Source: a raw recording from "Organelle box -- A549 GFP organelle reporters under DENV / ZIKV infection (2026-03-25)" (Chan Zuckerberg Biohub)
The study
Live A549 human lung adenocarcinoma cells, each well carrying one GFP-tagged organelle marker (NPM1, H2BC21, ACTB, SLC3A2 or G3BP1), were imaged in 3D every 6 h on a spinning-disk confocal in two uninfected wells, a Dengue-virus well and a Zika-virus well. The collection allows organelles and cell shape to be compared with and without infection.

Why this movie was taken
It is one field of uninfected control well B2, one of 16 uninfected fields with this marker, against 9 Dengue and 9 Zika fields. Left panel: GFP-tagged H2BC21, a histone marking chromatin, as a maximum projection that may not span the cells' whole depth (gamma 0.7; the brightest parts can saturate). Right panel: the same field in label-free phase, reconstructed from brightfield, one plane. Scale 0.353 µm per pixel. There are only 4 frames, at 0, 6, 12 and 18 h after the first, so cells can move, divide or detach unseen between frames. No virus was added here, and no channel reports infection. No correction for bleaching, drift or focus was added. Fields of one well may overlap and are not independent replicates.

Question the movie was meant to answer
Without virus, how do the nuclei and chromatin, and the number, shape and arrangement of the cells, compare from frame to frame over 18 h?

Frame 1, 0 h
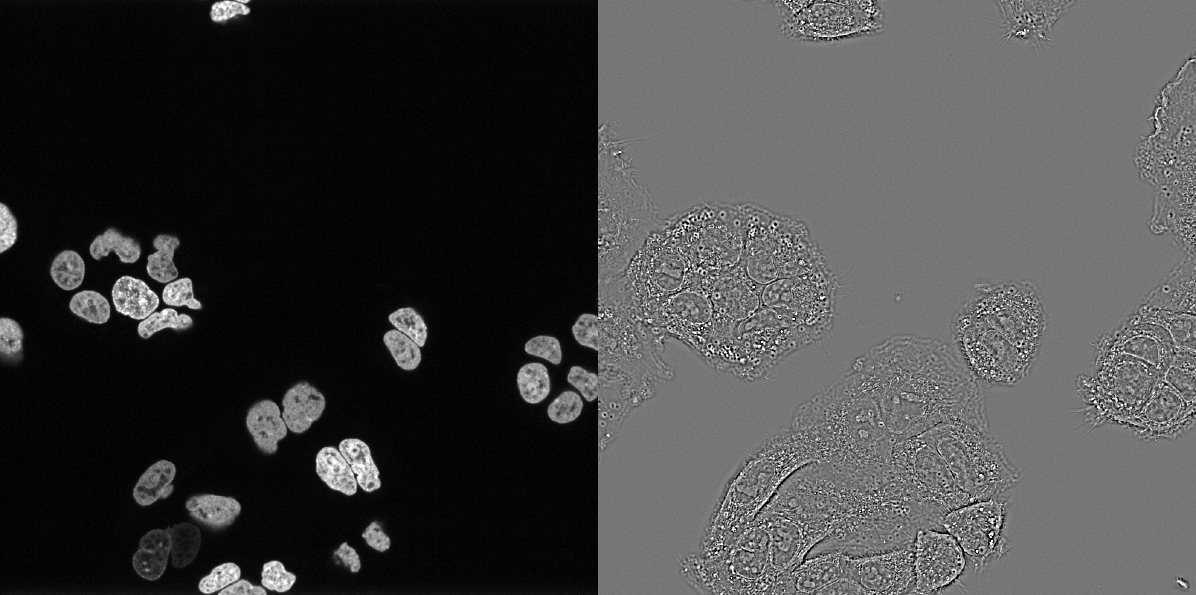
A549 cells are lung carcinoma cells that grow as attached epithelial islands, and tagged H2BC21 reports their chromatin because the histone is built into nucleosomes. During interphase, chromatin fills the nucleus except where nucleoli exclude it. At division it condenses into chromosomes and is shared between two daughters. This uninfected well asks how much nuclei and islands change over 18 h without virus, the baseline for the Dengue and Zika wells.

The culture is sparse and almost entirely in interphase: about 30 nuclei are in view, most with dark, nucleolus-like gaps, and none shows clear metaphase or anaphase chromosomes. One division has probably just ended at the edge of the lower island, where two small, ragged nuclei of about 70 µm² lie in adjoining cells that are still thick and sharply outlined in phase. One large nucleus in the compact island has bright chromatin clumps, which may mean approaching mitosis or simply more heterochromatin. Its neighbours include bent, lobed and budded nuclei, so irregular shape exists here without added virus, as is common in aneuploid cancer lines. Several other nuclei sit in close pairs, probably sisters or binucleate cells; one frame cannot separate these. H2B signal differs greatly between nuclei, most likely through expression, DNA content or depth in the projection.

In phase, most cells adhere in islands with thin spread margins and granular cytoplasm, leaving ample open substrate for migration and growth.

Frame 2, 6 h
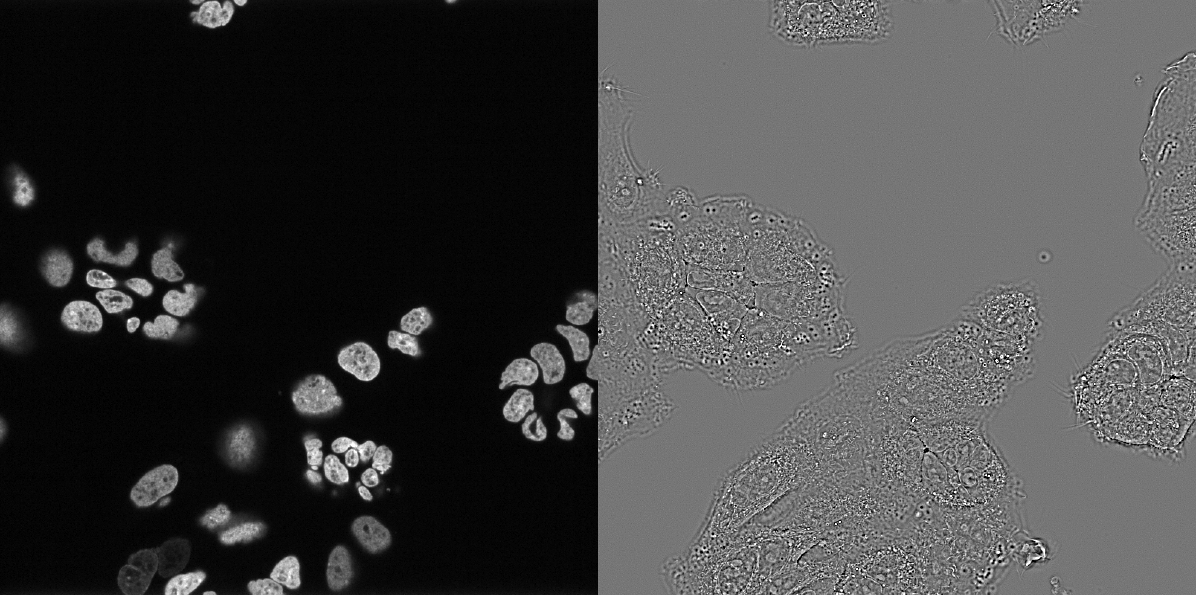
Several cells have probably gone through mitosis, and not all of them cleanly. In the compact island, the nucleus with coarse chromatin is gone, and three smallish nuclei and a smaller fragment occupy its place. A faint H2B-positive neck joins two of the three, probably a chromatin bridge left by incomplete separation, so a multipolar or missegregating division is likely. In the lower island, the bright close pair is replaced by a cluster of roughly ten small nuclei. They are smooth-edged, with nucleolus-like gaps, and the cells there remain spread, so micronucleation after failed or multipolar mitosis, perhaps of a binucleate cell, fits better than apoptosis. In drug-stressed HeLa cells, multipolar mitoses usually left multinucleated cells (PMC2851613). Mitosis itself fell between frames.

Nearby, one elongated nucleus has given way to two ragged, parallel nuclei without clear nucleoli, probably new daughters. The earlier daughter pair at that island's edge has recovered normally: its nuclei are larger and smooth, near 125 µm² each, and its cells have flattened, as expected when chromatin decondenses in early G1.

In the right-hand island, bent nuclei ring a space holding only faint H2B haze, so a cell there probably keeps its chromatin mostly outside the projected depth and may be indenting its neighbours. Several other blurred nuclei probably also lie partly outside that depth. The lower island has spread to meet the formerly separate two-nucleus cell. Such multinucleation needs no virus.

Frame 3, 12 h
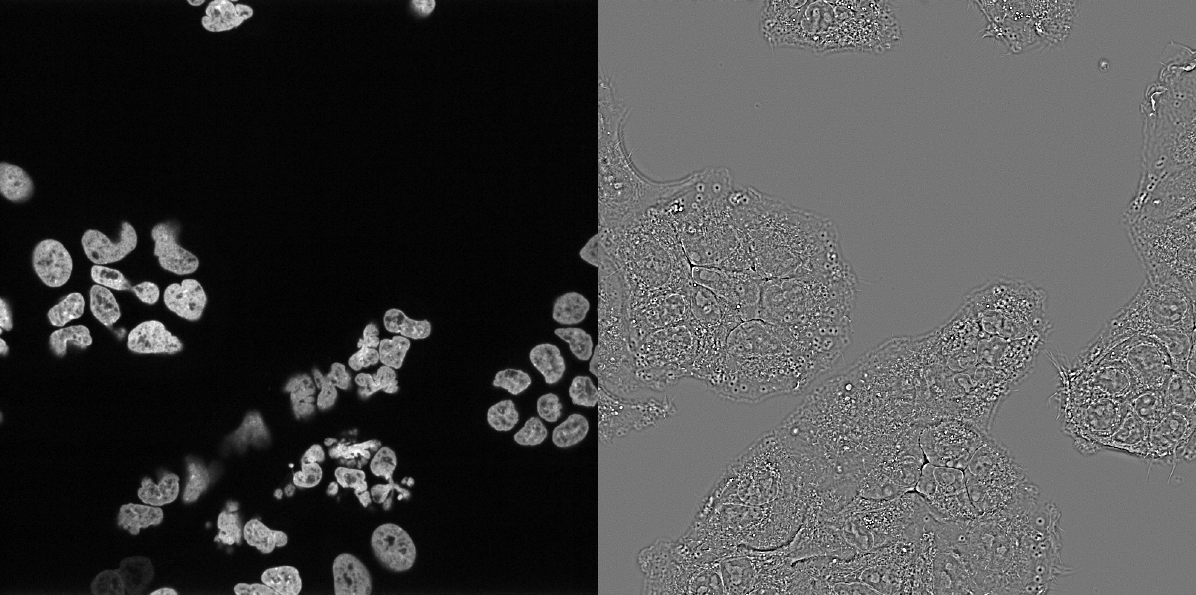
The cells keep cycling despite poor chromosome segregation. Two large, smooth nuclei in the lower island have given way to a chain of smaller, lobed and fissured nuclei, and the large oval nucleus nearby to two lobed ones. In the compact island, two smaller nuclei replace a round one. Division between frames is likely, although migration could contribute. The daughter pair at the lower island's edge meanwhile grows smoothly: the larger nucleus now measures about 200 µm² with clear nucleoli, and its total H2B signal is roughly double that at 6 h, consistent with passage through S phase, though poorer depth coverage at 6 h may add to the rise.

The H2B-positive neck between two compact-island nuclei persists and is clearer than at 6 h, which strengthens the chromatin-bridge reading; the third nucleus of that group now also shows a strand to a small chromatin body. The micronucleated cluster persists with scattered micronuclei and strands. Phase shows cell boundaries dividing it among at least three cells, which favours multipolar cleavage over one giant multinucleated cell. Its one bright, stringy chromatin mass may be condensing chromosomes or a damaged nucleus; without an obviously rounded cell there, neither is certain.

The presumed daughters that looked ragged at 6 h are now lobed, and one has small satellites, so their nuclei are not recovering. In the right-hand island a small nucleus now occupies the formerly hazy centre, and the surrounding crescents have become fuller, as if a local indentation had relaxed or young nuclei had expanded. All islands stay spread, arguing against widespread death.

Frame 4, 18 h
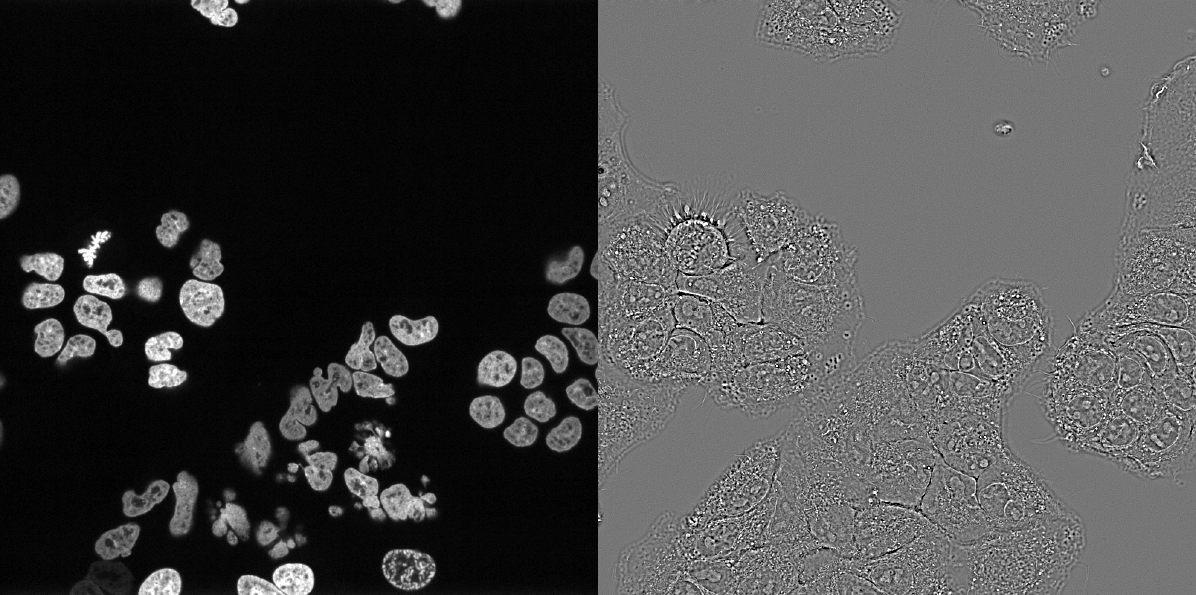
A dividing cell is finally caught in mitosis. In the compact island, a cell has rounded up and its chromosomes form a bright, ragged bar about 15 µm long, at or near metaphase, while retraction fibres keep it attached to the substrate. It probably came from the crescent nucleus there, so a bent nucleus need not block mitotic entry. Around it, the large oval nucleus, the elongated one and the bright lobed one have each given way to a pair, probably daughters. A faint H2B link still joins two nuclei bridged at 12 h, and no cell boundary is evident between them in phase. The other bridged nucleus now carries a rounded chromatin bud on a neck.

At the lower island's edge, a nucleus of the smoothly growing daughter pair now has chromatin condensed into sharp clumps at its border and throughout its interior, probably late G2 or prophase. If it is the same nucleus, it has gone from new daughter to the threshold of mitosis within 18 h. The chain nuclei have smoother borders and clearer nucleoli, consistent with decondensation after division. The ragged daughters of 6 h have both become micronucleated clusters. They show no rounding in either frame and divided too recently for another mitosis to be likely, so continued interphase budding or fragmentation fits; in drug-stressed HeLa cells, buds could appear hours after mitosis (PMC2851613). The stringy mass has loosened into a petal-like cluster without a rounded cell, favouring abnormal mitotic exit or nuclear damage over ordinary chromosome condensation.

The islands remain spread, and the compact and lower islands now touch. Uninfected cells therefore combine continued proliferation with abnormal nuclei, so neither alone would indicate infection.

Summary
A549 cells adhere, spread and divide within islands, packaging DNA with tagged H2BC21. Chromatin fills the interphase nucleus around its nucleoli, condenses for mitosis and relaxes again in the daughters. At 0 h, about 30 nuclei were nearly all in interphase, several already bent or lobed, and one pair at the lower island's edge had probably just been born. By 6 h, smaller nuclei, two of them joined by a faint H2B neck, had replaced a coarse-textured nucleus in the compact island, and a bright pair in the lower island had given way to about ten small nuclei. These changes suggest mitoses between frames, some faulty. By 12 h, more small or lobed nuclei had appeared, the neck was clearer, and phase boundaries divided the micronucleated cluster, with its stringy chromatin mass, among at least three cells. At 18 h, a rounded cell in the compact island had a metaphase-like chromosome bar, the only clear mitotic figure caught, and a nucleus descended from the edge pair was probably in late G2 or prophase. Micronucleated clusters had become more numerous in the lower island, while the right-hand nuclei stayed mostly smooth. Islands remained attached and widened throughout.

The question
This movie answers partly. Comparing 0 with 18 h, the compact island goes from seven to roughly thirteen nuclei or mitotic figures, and the lower island also gains many. Fragmentation means nuclei no longer equal cells there, and movement across the field edge contributes to the right-hand gain. Most chromatin keeps an interphase texture with nucleolar gaps; buds and lobes exist at 0 h, and later frames add many micronuclei and bridges. Phase shows cells covering about 42% of the field at 0 h and 58% at 18 h, the lower island meeting a separate cell by 6 h and touching the compact island by 18 h. Six-hour intervals hide lineages, deaths and division outcomes, and several nuclei at 6 h lie partly outside the sampled depth. Fields of another uninfected well also show mitoses and lobed nuclei, but no comparably large micronucleated cluster. So few fields cannot give the normal frequency of these abnormalities or show how infection differs.

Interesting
1. Micronucleated clusters accumulate in the lower island, and two presumed daughters go from ragged at 6 h to fragmented at 18 h without visible rounding, while the edge pair there grows smoothly. Faulty mitosis may start the damage and interphase budding extend it; related cells may share a defect, and light damage or the tag could contribute. The clustering is clear, its cause uncertain. Test it with lineage imaging every few minutes, centrosome and lamin labels, and unimaged and untagged controls.

2. An H2B-positive link joins two compact-island nuclei at 6 and 12 h and probably still at 18 h. Chromatin bridges can delay abscission for hours and later break, or end in furrow regression (PMC8699595); phase shows no evident boundary between these nuclei. I am moderately sure it is a bridge, since overlap in projection could mimic it. Test it with 3D stacks, membrane and nuclear-envelope markers, and staining for the bridge protein PICH and for the DNA-damage marker γH2AX.

3. Crescent nuclei in the right-hand island at 6 h ring a space with only faint H2B haze; by 12 h a small nucleus lies there and the crescents are fuller. One crescent in the compact island probably entered mitosis by 18 h. A cell lying or rounding above the sampled depth may have indented its neighbours, or the smallest crescents may be young daughters still expanding; vacuoles or cell-in-cell engulfment are less supported. The shape change is clear; the mechanism is a guess. Test it with membrane and lamin labels in fast 3D imaging, with and without myosin inhibition.

